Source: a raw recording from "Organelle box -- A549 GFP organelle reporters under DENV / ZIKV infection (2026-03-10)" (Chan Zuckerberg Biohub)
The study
Live A549 human lung adenocarcinoma cells, each well carrying one GFP-tagged organelle marker, were imaged in 3D every 6 h on a spinning-disk confocal in two uninfected wells, a Dengue-virus well and a Zika-virus well. The collection allows organelle appearance to be compared across these conditions.

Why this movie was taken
It is one uninfected control field (well A1) among many fields with this marker; nobody chose it for its content. Left panel: GFP-tagged NPM1, a nucleolus marker, as a maximum projection that may not span the cells' whole depth, shown with gamma 0.7; the brightest parts can saturate. Right panel: the same field in label-free phase reconstructed from brightfield, one plane only. Scale 0.353 µm per pixel (GFP reduced in size). There are only 4 frames, at 0, 6, 12 and 18 h after the first, so cells can move, divide or detach unseen between frames. Contrast is fixed across the movies with this marker; bleaching, drift and focus are not corrected. Virus dose is not given.

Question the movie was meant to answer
Without virus, what do the NPM1 signal and the cells' shape, number and position look like over 18 h, and do they change?

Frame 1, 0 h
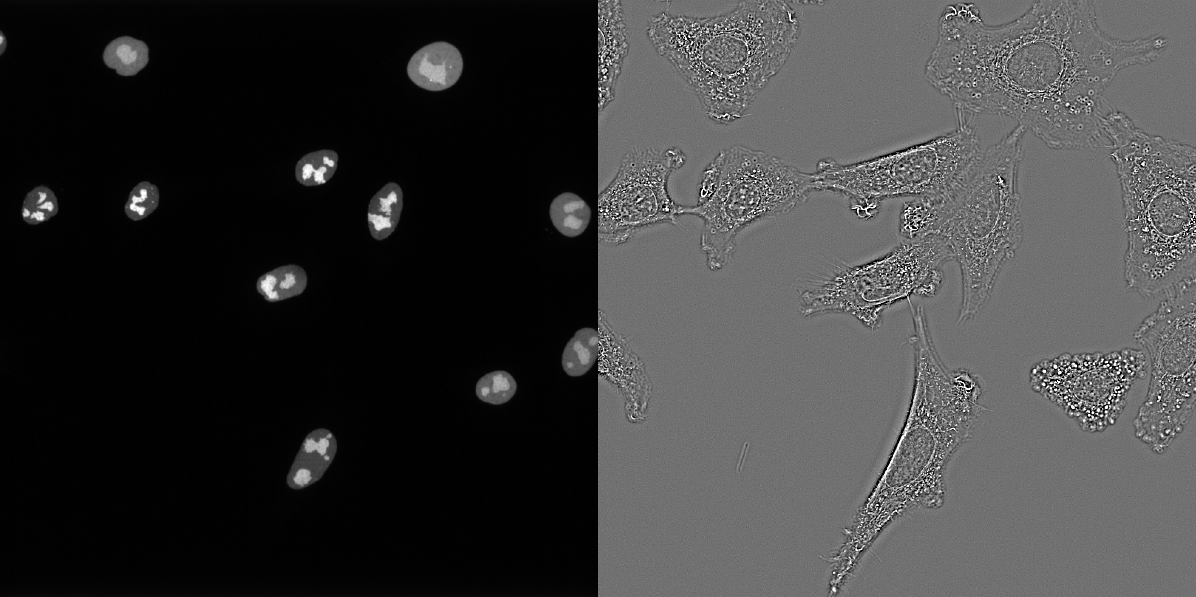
These A549 cells are adherent lung carcinoma cells whose nuclei contain nucleoli, condensates built around ribosomal DNA where rRNA is transcribed, processed and packed into ribosomal subunits. NPM1 forms much of their outer granular component by binding rRNA and arginine-rich proteins [PMC4786410], and it is known to exchange with a nucleoplasmic pool. Nucleolar stress can push it into that pool [PMC5133708], and mitosis disperses it. This uninfected field gives the baseline against which dengue or Zika effects would be judged.

The cells are in interphase: every clearly visible nucleus has an intact outline and one to a few NPM1-rich nucleoli, and no cell is rounded for division. The irregular, lobed nucleoli fit active ribosome production, though their shape does not measure it. The cells already fall into two groups. In six nuclei the nucleoli hold roughly 3.5 to 6 times the nucleoplasmic NPM1 signal, whereas in five others, including that of the broad cell at the top, the ratio is only about two. Both groups contain small and large nuclei, so size alone does not set it; tag expression, clonal differences, ploidy or mild stress could. The smallest two nuclei, neighbours at the left, carry extra NPM1 specks and may belong to young G1 cells.

The culture is sparse, and most cells are spread or elongated, some touching through thin processes. One compact cell at lower right is packed with granules or surface blebs, possibly stressed, yet keeps distinct nucleoli.

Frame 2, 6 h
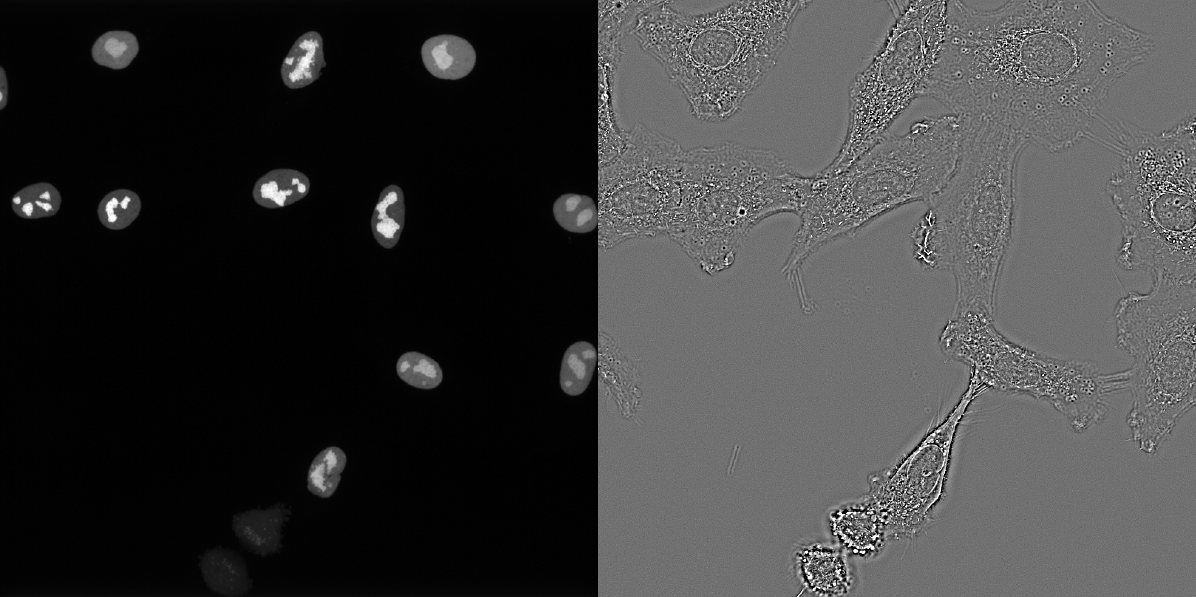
A cell has just divided. At the bottom, two compact, bleb-edged neighbours hold dim NPM1 throughout the cell body, plus one granular bar in each; the two bars lie parallel and face each other across the cleft between the cells. This fits telophase: NPM1 is known to coat the mitotic chromosomes as part of the perichromosomal layer [PMC4032110], so the bars are probably the two separated chromosome sets, while the rest of the NPM1 has yet to re-enter new nuclei. Leakage from injured cells would not explain matched, parallel bars.

The parent is uncertain. The central cell is no longer in place; it may have moved to the top, where a bright-nucleolus cell now sits, or down beside the pair. In the latter case the elongated bottom cell could be the parent, because the nucleus now next to the pair is smaller and notched, with ragged strips in place of two separate masses.

The granule-packed cell probably migrated toward the middle, where a spread cell with similar nucleoli now trails thin retraction fibres. This weakens my suggestion that it was stressed; recent division or incomplete spreading also fits.

Several interphase nuclei have grown. The two at the left, the one beside the central gap and the granule-packed cell's gained about 20 to 40% in area and in total NPM1 signal, as expected of growing cells, though flattening adds to area. Nucleoli change shape, as in the central elongated nucleus, whose two masses now appear joined, by fusion or projection overlap. Nothing suggests a field-wide nucleolar stress response.

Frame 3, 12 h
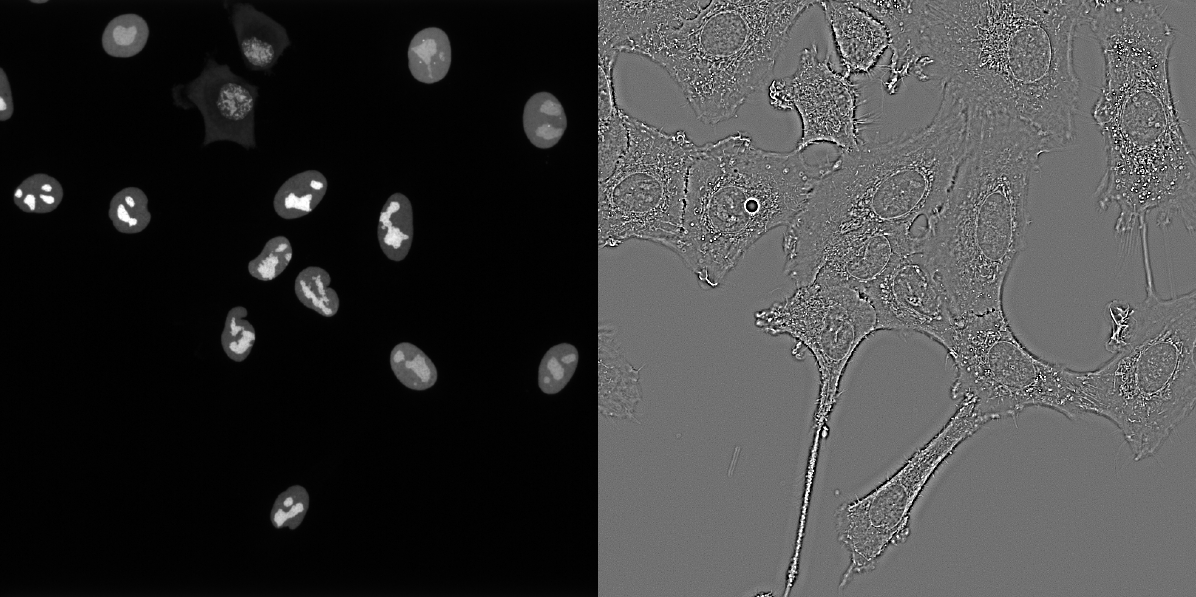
A second division has probably occurred, and its products show NPM1 at a later step of its return to nucleoli. Near the top, two compact, spiky cells now sit where one elongated cell was, and their summed NPM1 signal is close to that cell's. NPM1 forms a granular mesh in each small nucleus, about 90 and 125 µm², with some left in the cytoplasm. Early G1 daughters fit best: nuclear import is under way, and the fine NPM1 bodies have yet to join into large nucleoli. Compared with the 6 h pair, where NPM1 marked only bars of chromosomes, these cells have rebuilt nuclei that retain it.

That earlier pair can't be followed with confidence. Three indented nuclei with well-formed nucleoli now lie near the middle, and one cell there drags a long tail toward the pair's old site. One of the three, deeply notched with ribbon-like nucleoli, resembles the nucleus that lay beside the pair; if so, the small nucleus now low in the field could be a daughter. Entry from outside is also possible.

Division and probably immigration have raised the nuclei in view from 14 to 17, edge fragments included. The other trackable nuclei keep distinct nucleoli and their own nucleolus-to-nucleoplasm contrast. Several keep growing: the two at the left are now about half again as large in area as at 0 h, consistent with progress through interphase, although cell spreading may contribute.

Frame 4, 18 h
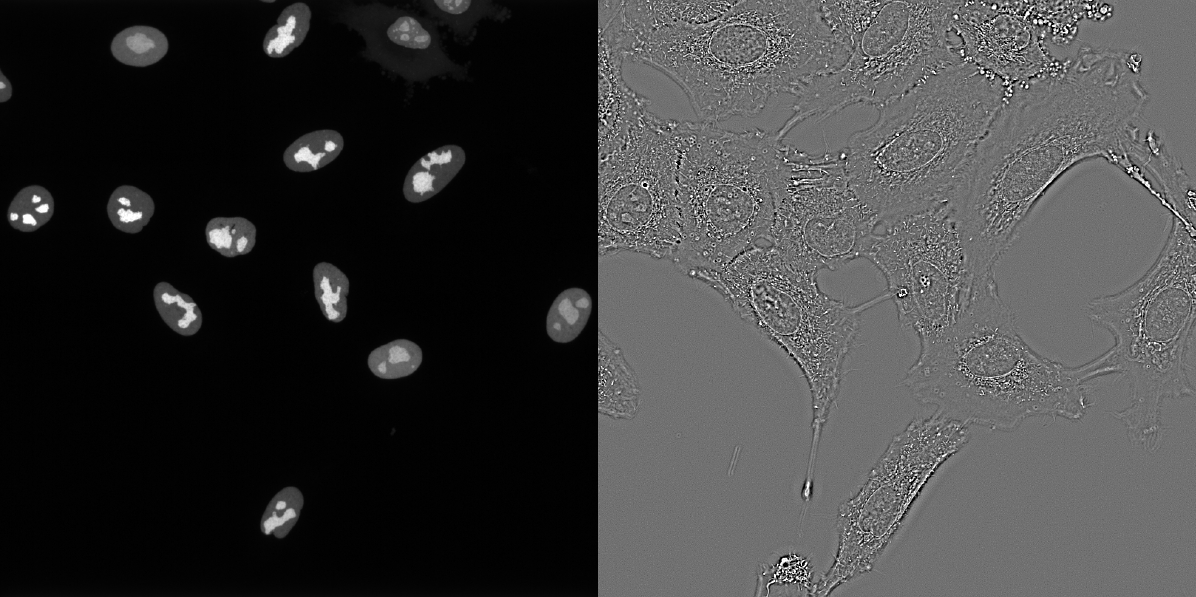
A third division has probably occurred near the top right. A bleb-edged cell there, with a similar partner cut off by the edge, has a small nucleus with a few larger nucleoli and many fine NPM1 specks, probably prenucleolar bodies, while some NPM1 lingers in its cytoplasm. That fits a daughter further along in nuclear import than the 12 h pair, and two neighbours in the same state make injury less likely. Two low-contrast cells on this side are gone. The broad cell at the top is the likelier parent: the new pair lies within about 15 µm of its nucleus and has the same twofold nucleolar contrast. The other was some 50 µm away and may have left past the edge.

The spiky pair is no longer recognizable. A nucleus near their old site, with another cut off by the edge beside it, has large, bright nucleoli and may be one of them with its mesh coalesced, but at about 205 µm² it would have grown by more than half in 6 h, so this is uncertain.

The central cells seem to be settling after migration: their nuclei smooth out, the hook straightening and one notch remaining shallow, while the tailed cell broadens and withdraws its tail, which now ends in a rounded tip with a thin fibre behind it, probably by actomyosin contraction. Nucleoli keep remodelling: two strips join in one nucleus, while a chain nearly separates in another, though projection could mimic both.

Tracked nuclei retain NPM1-rich nucleoli, so the uninfected baseline is growth, movement and division without field-wide NPM1 dispersal.

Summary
NPM1 gathers in the nucleolus's granular component, where ribosomal subunits are assembled; it is known to disperse in mitosis, partly onto the chromosome surface [PMC4032110], and to return as rRNA synthesis resumes. At 0 h the A549 cells were sparse, all clearly visible nuclei were in interphase, and NPM1 contrast differed between cells. Trackable interphase nuclei kept NPM1-rich nucleoli to 18 h, or as long as they stayed in view, while several nuclei grew, the nucleoli appeared to join, separate or round up, and the cells migrated and spread.

Against this background, three events look like late mitosis or mitotic exit. At 6 h two compact neighbours held dim NPM1 throughout their bodies and in two parallel, facing bars, probably the separated chromosome sets of telophase. At 12 h two spiky cells had a fine nuclear mesh with some cytoplasmic NPM1. At 18 h a bleb-edged pair had discrete nucleoli and fine specks with a little cytoplasmic NPM1. These are different cells, so the order early, middle and late return is inferred. Between 12 and 18 h the central cells lost most nuclear notches, and the long-tailed cell broadened as its tail shortened.

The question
The movie answers this partly. Without virus, NPM1 stays nucleolar in the trackable interphase cells, with stable differences in nucleolar contrast between cells and no field-wide dispersal. Individual nucleoli change shape. The transient exceptions are the pairs at 6, 12 and 18 h, dividing or recently divided. Shape and position clearly change: cells migrate, extend and retract, and make more contacts by 12–18 h. Nuclei in view, including edge fragments and the 6 h pair, go from 12 to 14, 17 and 16, but migration prevents reading this as a division rate. Six-hour gaps hide parentage, losses and most of each division. One field cannot define normal variation or, without infected fields, show a virus effect.

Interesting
1. Two neighbouring nuclei at the left start as the smallest in view and grow by about 60 and 80% in area over 18 h, with total NPM1 signal up by more than half. Their nucleoli become smoother without shrinking in area, so consolidation in growing G1 cells, possibly sisters, explains this better than falling rRNA transcription. Confidence is high in the growth, moderate in the smoothing and low in the cause, since flattening also enlarges a projected nucleus. Frequent 3D imaging with nascent-rRNA labelling and a cell-cycle reporter would separate these.

2. Cells split into a group with about twofold nucleolar contrast and one with roughly three- to sixfold. Members of the low group that stay in view keep it to 18 h, and the probable daughters of the broad cell share it, suggesting a lasting, perhaps inherited state rather than brief stress. Similar cells occur in another uninfected well. Tag expression or ploidy could explain it. Confidence is good in its persistence, low in the cause. Staining total NPM1 and DNA content in the same cells would test this.

3. Cytoplasmic NPM1 coexists with reforming nucleolar bodies at 12 and 18 h, so import and nucleolar assembly may overlap. The mitotic-exit reading is likely, because each case is a pair and the 6 h pair shows chromosome-like bars. Imaging every few minutes with chromatin and nuclear-envelope markers would time the steps and, with a death dye, exclude injury.

